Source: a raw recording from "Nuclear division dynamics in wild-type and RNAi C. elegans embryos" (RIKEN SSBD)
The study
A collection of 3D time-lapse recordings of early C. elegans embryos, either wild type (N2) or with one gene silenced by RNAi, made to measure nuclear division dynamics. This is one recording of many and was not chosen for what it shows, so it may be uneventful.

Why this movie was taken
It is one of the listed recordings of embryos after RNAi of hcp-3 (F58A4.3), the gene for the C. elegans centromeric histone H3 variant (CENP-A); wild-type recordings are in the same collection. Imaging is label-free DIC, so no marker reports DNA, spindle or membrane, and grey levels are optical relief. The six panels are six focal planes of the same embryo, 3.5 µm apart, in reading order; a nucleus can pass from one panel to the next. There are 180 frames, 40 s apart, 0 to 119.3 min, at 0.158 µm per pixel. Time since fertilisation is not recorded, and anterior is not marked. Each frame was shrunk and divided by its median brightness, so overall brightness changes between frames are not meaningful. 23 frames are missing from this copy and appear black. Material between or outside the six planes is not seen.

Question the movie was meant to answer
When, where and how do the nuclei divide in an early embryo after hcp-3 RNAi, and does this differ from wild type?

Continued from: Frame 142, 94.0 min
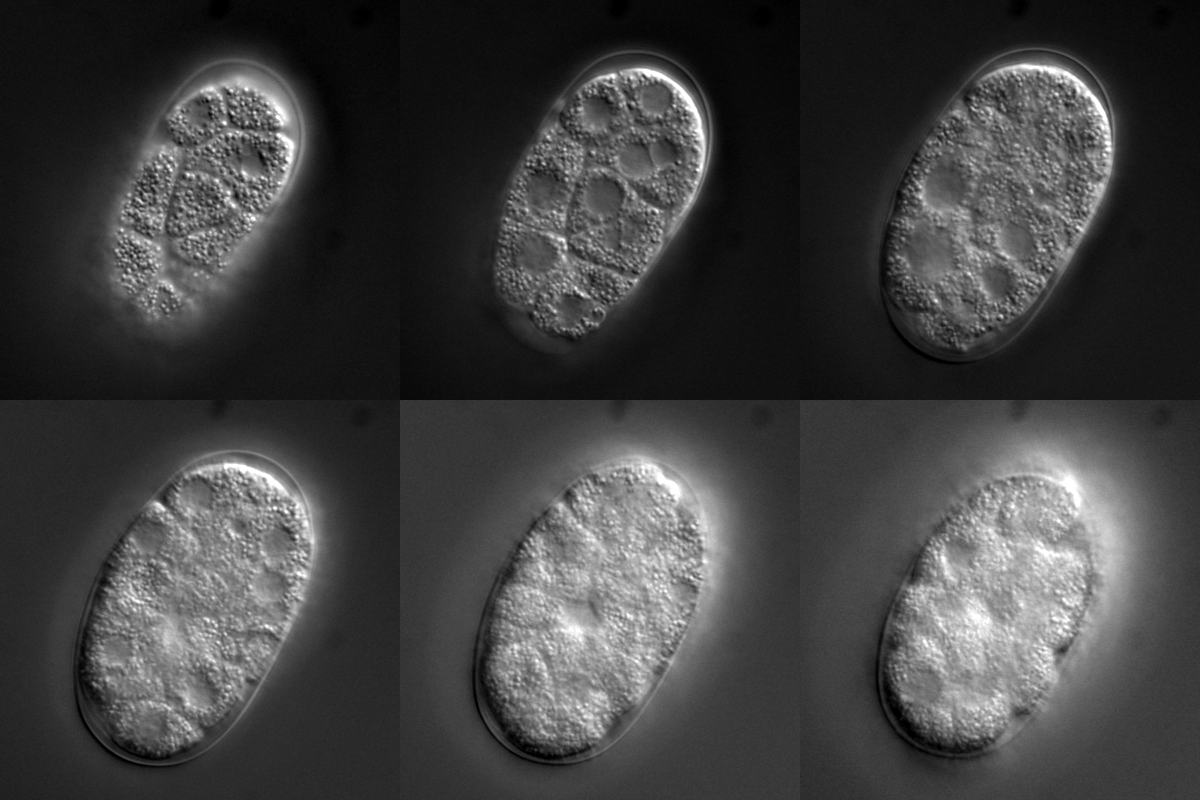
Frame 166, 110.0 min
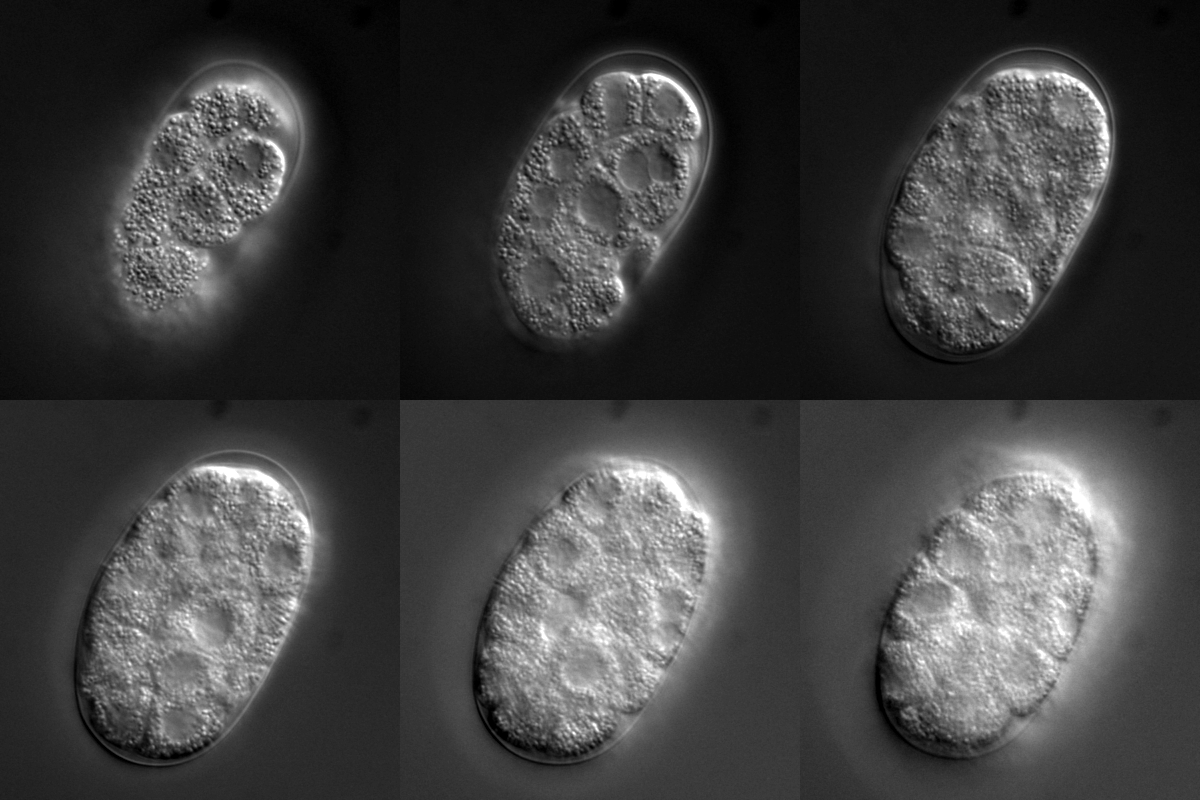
The embryo is now a patchwork of cells in long interphase and cells still cycling. The anterior AB cells keep their nuclei throughout, more than 20 min after these re-formed. The presumed MSa keeps two bodies pressed together but still partitioned, so separate compartments can persist without fusing, and MSp keeps one large nucleus. Both are more than 35 min past MS's own mitotic entry, against a 22–24 min cycle in other work (PMC4152275), so they look delayed if correctly identified.

Two posterior AB cells finally move on. One on the flank loses its large nucleus by 96.6 min, and two smaller nuclei occupy this region by 110.0 min, probably after division. Its hinder neighbour, which once held unequal bodies, has a nucleus that becomes indistinct around 100–102 min, more than 30 min after its birth; a large one is clear again by 107.3 min, but no furrow is traced.

Two nuclei side by side in the deepest plane from 95.3 to about 104 min lie where C divided, so they are probably its daughters'. Two other large nuclei, probably Ea and Ep, shift inward: the front one passes from the third to the fourth plane and the hind one moves about 4 µm toward the centre. This fits the ingression that starts gastrulation near the 26-cell stage (PMC4152275), and the gap opening along that flank may mark where they leave the surface.

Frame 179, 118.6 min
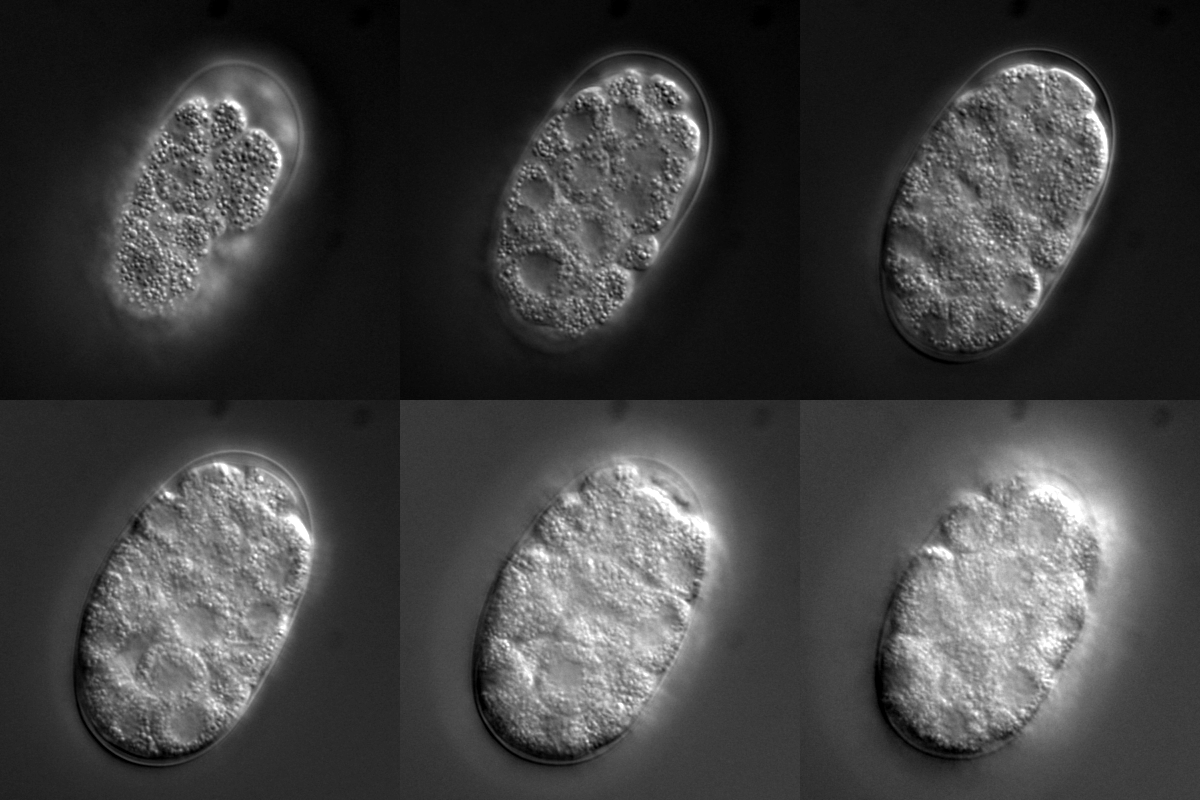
The anterior AB cells end their long interphase and divide, so whatever prolonged this cycle did not stop it. Their nuclei, visible from 86.6 min, blur by 111–112.6 min as the anterior cortex turns lobed. A small new nucleus is distinct there by 115.3 min, probably in a daughter, about 4 min after breakdown. The small nucleus beside it is older, belonging to a flank cell that shifts forward.

The presumed MSa follows slightly later. Its two partitioned compartments give way to one broad profile by 112.6–114.0 min, then to an ill-defined granule-poor area by 116.0 min, fitting envelope breakdown. Persistent compartments thus do not bar mitotic entry; no furrow is established yet. MSp's large central nucleus also loses its outline around 112.6 min, and smooth patches nearby may be re-forming daughter nuclei. Both enter mitosis about 39–43 min after MS did, well beyond the 22–24 min cycle reported for wild type (PMC4152275).

Deeper, the paired flank nuclei fade by 116.0 min and a cleft appears, suggesting division or rearrangement. Several posterior cells keep large nuclei, so they remain in interphase. They include the presumed Ep, undivided for more than 35 min, although Ea and Ep normally have such a long cycle. Small granular cells bulge into the flank gap; their origin is unresolved.

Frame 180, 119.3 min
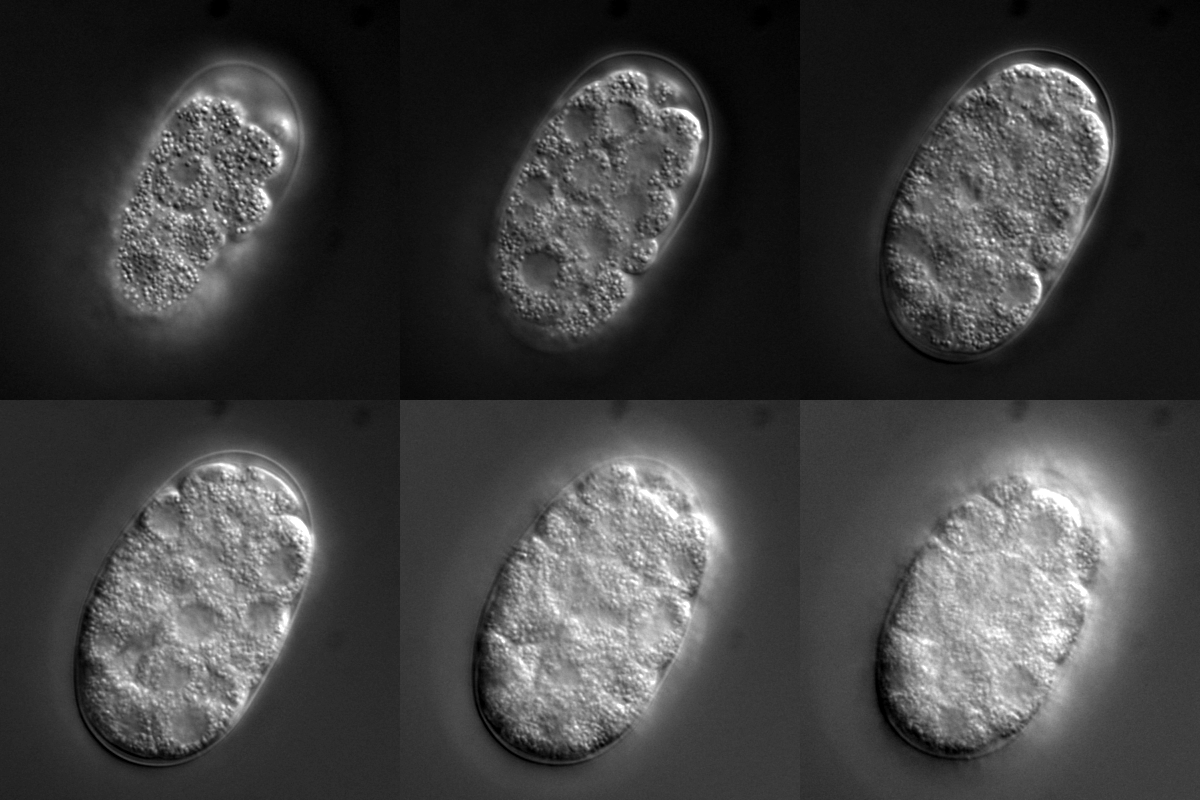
The presumed MSa probably moves into cytokinesis as the recording ends, while the rest of the embryo hardly changes in these 40 s. Its edge, nearly smooth in the second plane at 118.6 min, is now notched into two rounded bulges, with granule-poor areas inward of them, and the first plane shows a matching cleft. Its partitioned nuclei disappeared by about 116.0 min, so the notch fits an actomyosin furrow starting about 4 min after envelope breakdown, as in MS. Cortical blebbing or an existing cell boundary coming into view could also explain it, and no furrow is traced across.

The new anterior nucleus stays distinct, supporting its re-formation in a daughter. The large posterior nucleus in the second plane is unchanged, so that cell stays in interphase.

The embryo thus ends still dividing, but out of step. Across this recording, nuclear re-formation and the timing of mitotic entry look disturbed more than cytokinesis, as expected if kinetochores fail, although one embryo cannot show how constant the delays are.

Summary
Without CENP-A, kinetochores are expected to fail, while centrosomes, polarity and the contractile cortex can still drive division. This embryo fits that picture. Its pronuclei lie close together at 0.0 min, lose their envelopes by 5.3 min, and the zygote divides unequally by about 10 min. AB and P1 break down their envelopes at about 22 and 27–28 min, giving four cells in a normal arrangement by 31.3 min. Nuclei, however, re-form irregularly. AB holds several bodies at 12.7 min, facing patches flank the first boundary, and ABp and EMS hold partitioned nuclear bodies through 39.3 min.

ABa, ABp, EMS and P2 then enter mitosis in order between about 39 and 52 min, and P2 cuts off a small presumed P3 by 54.7 min. The four AB daughters follow at 59–64 min, MS and E at about 73 min and C at about 77 min, if correctly identified. The next AB round is spread out, from 77–82 min anteriorly to about 100 min posteriorly. The presumed Ea and Ep shift inward between 94 and 110 min, as in gastrulation. MSa, MSp and the anterior AB cells enter mitosis at about 111–116 min, and the many-celled embryo is still dividing at the end.

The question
The movie answers this partly. Divisions keep a normal-looking order, polarity and cytokinesis. Two features differ from wild-type recordings. First, nuclei re-form as several bodies, where wild-type AB and P1 each re-form one. Second, mitotic entry is late and uneven: AB to ABa takes about 16–17 min against 13–14, P1 lags AB by 5–6 min against 1–3, and EMS follows ABa by 8 min against about 4. MSa and MSp take about 39–43 min, where 22–24 is reported (PMC4152275). The P1 lag is absent from a second hcp-3 RNAi embryo, so it varies. DIC shows neither DNA nor kinetochores, so missegregation is inferred. Later identities are probable only, and knockdown strength is unknown.

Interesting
1. The zygote contains a third pronucleus-sized disc at 0.0 min (fifth plane); two wild-type embryos and the second hcp-3 embryo show only two. It could be extra maternal chromatin from a failed polar-body extrusion, although C. elegans meiosis tolerates CENP-A loss (PMC8259991). Confidence is high for the disc, low for its origin. Filming meiosis with histone and tubulin markers, and counting polar bodies, would test it.

2. P1 and its descendants EMS and P2 are late, yet cells such as MS furrow 4–5 min after envelope breakdown. Damaged or unevenly divided chromatin may delay interphase through the replication checkpoint, which acts more strongly in P1 (PMC5058509), while mitosis itself runs on time. Confidence is high for the early timing, low for the cause. Labelled histone plus chk-1 or atl-1 co-depletion would test it.

3. Lobed nuclei recur down one line, from EMS to MS to MSa, and their compartments stay unfused yet lose definition together (also in ABp at 40.0–42.7 min). Missegregation at each division with a shared cytoplasmic clock could explain both. Confidence is moderate, since the later identities rest on tracking in DIC. Lamin and membrane markers with lineage tracing would test it.

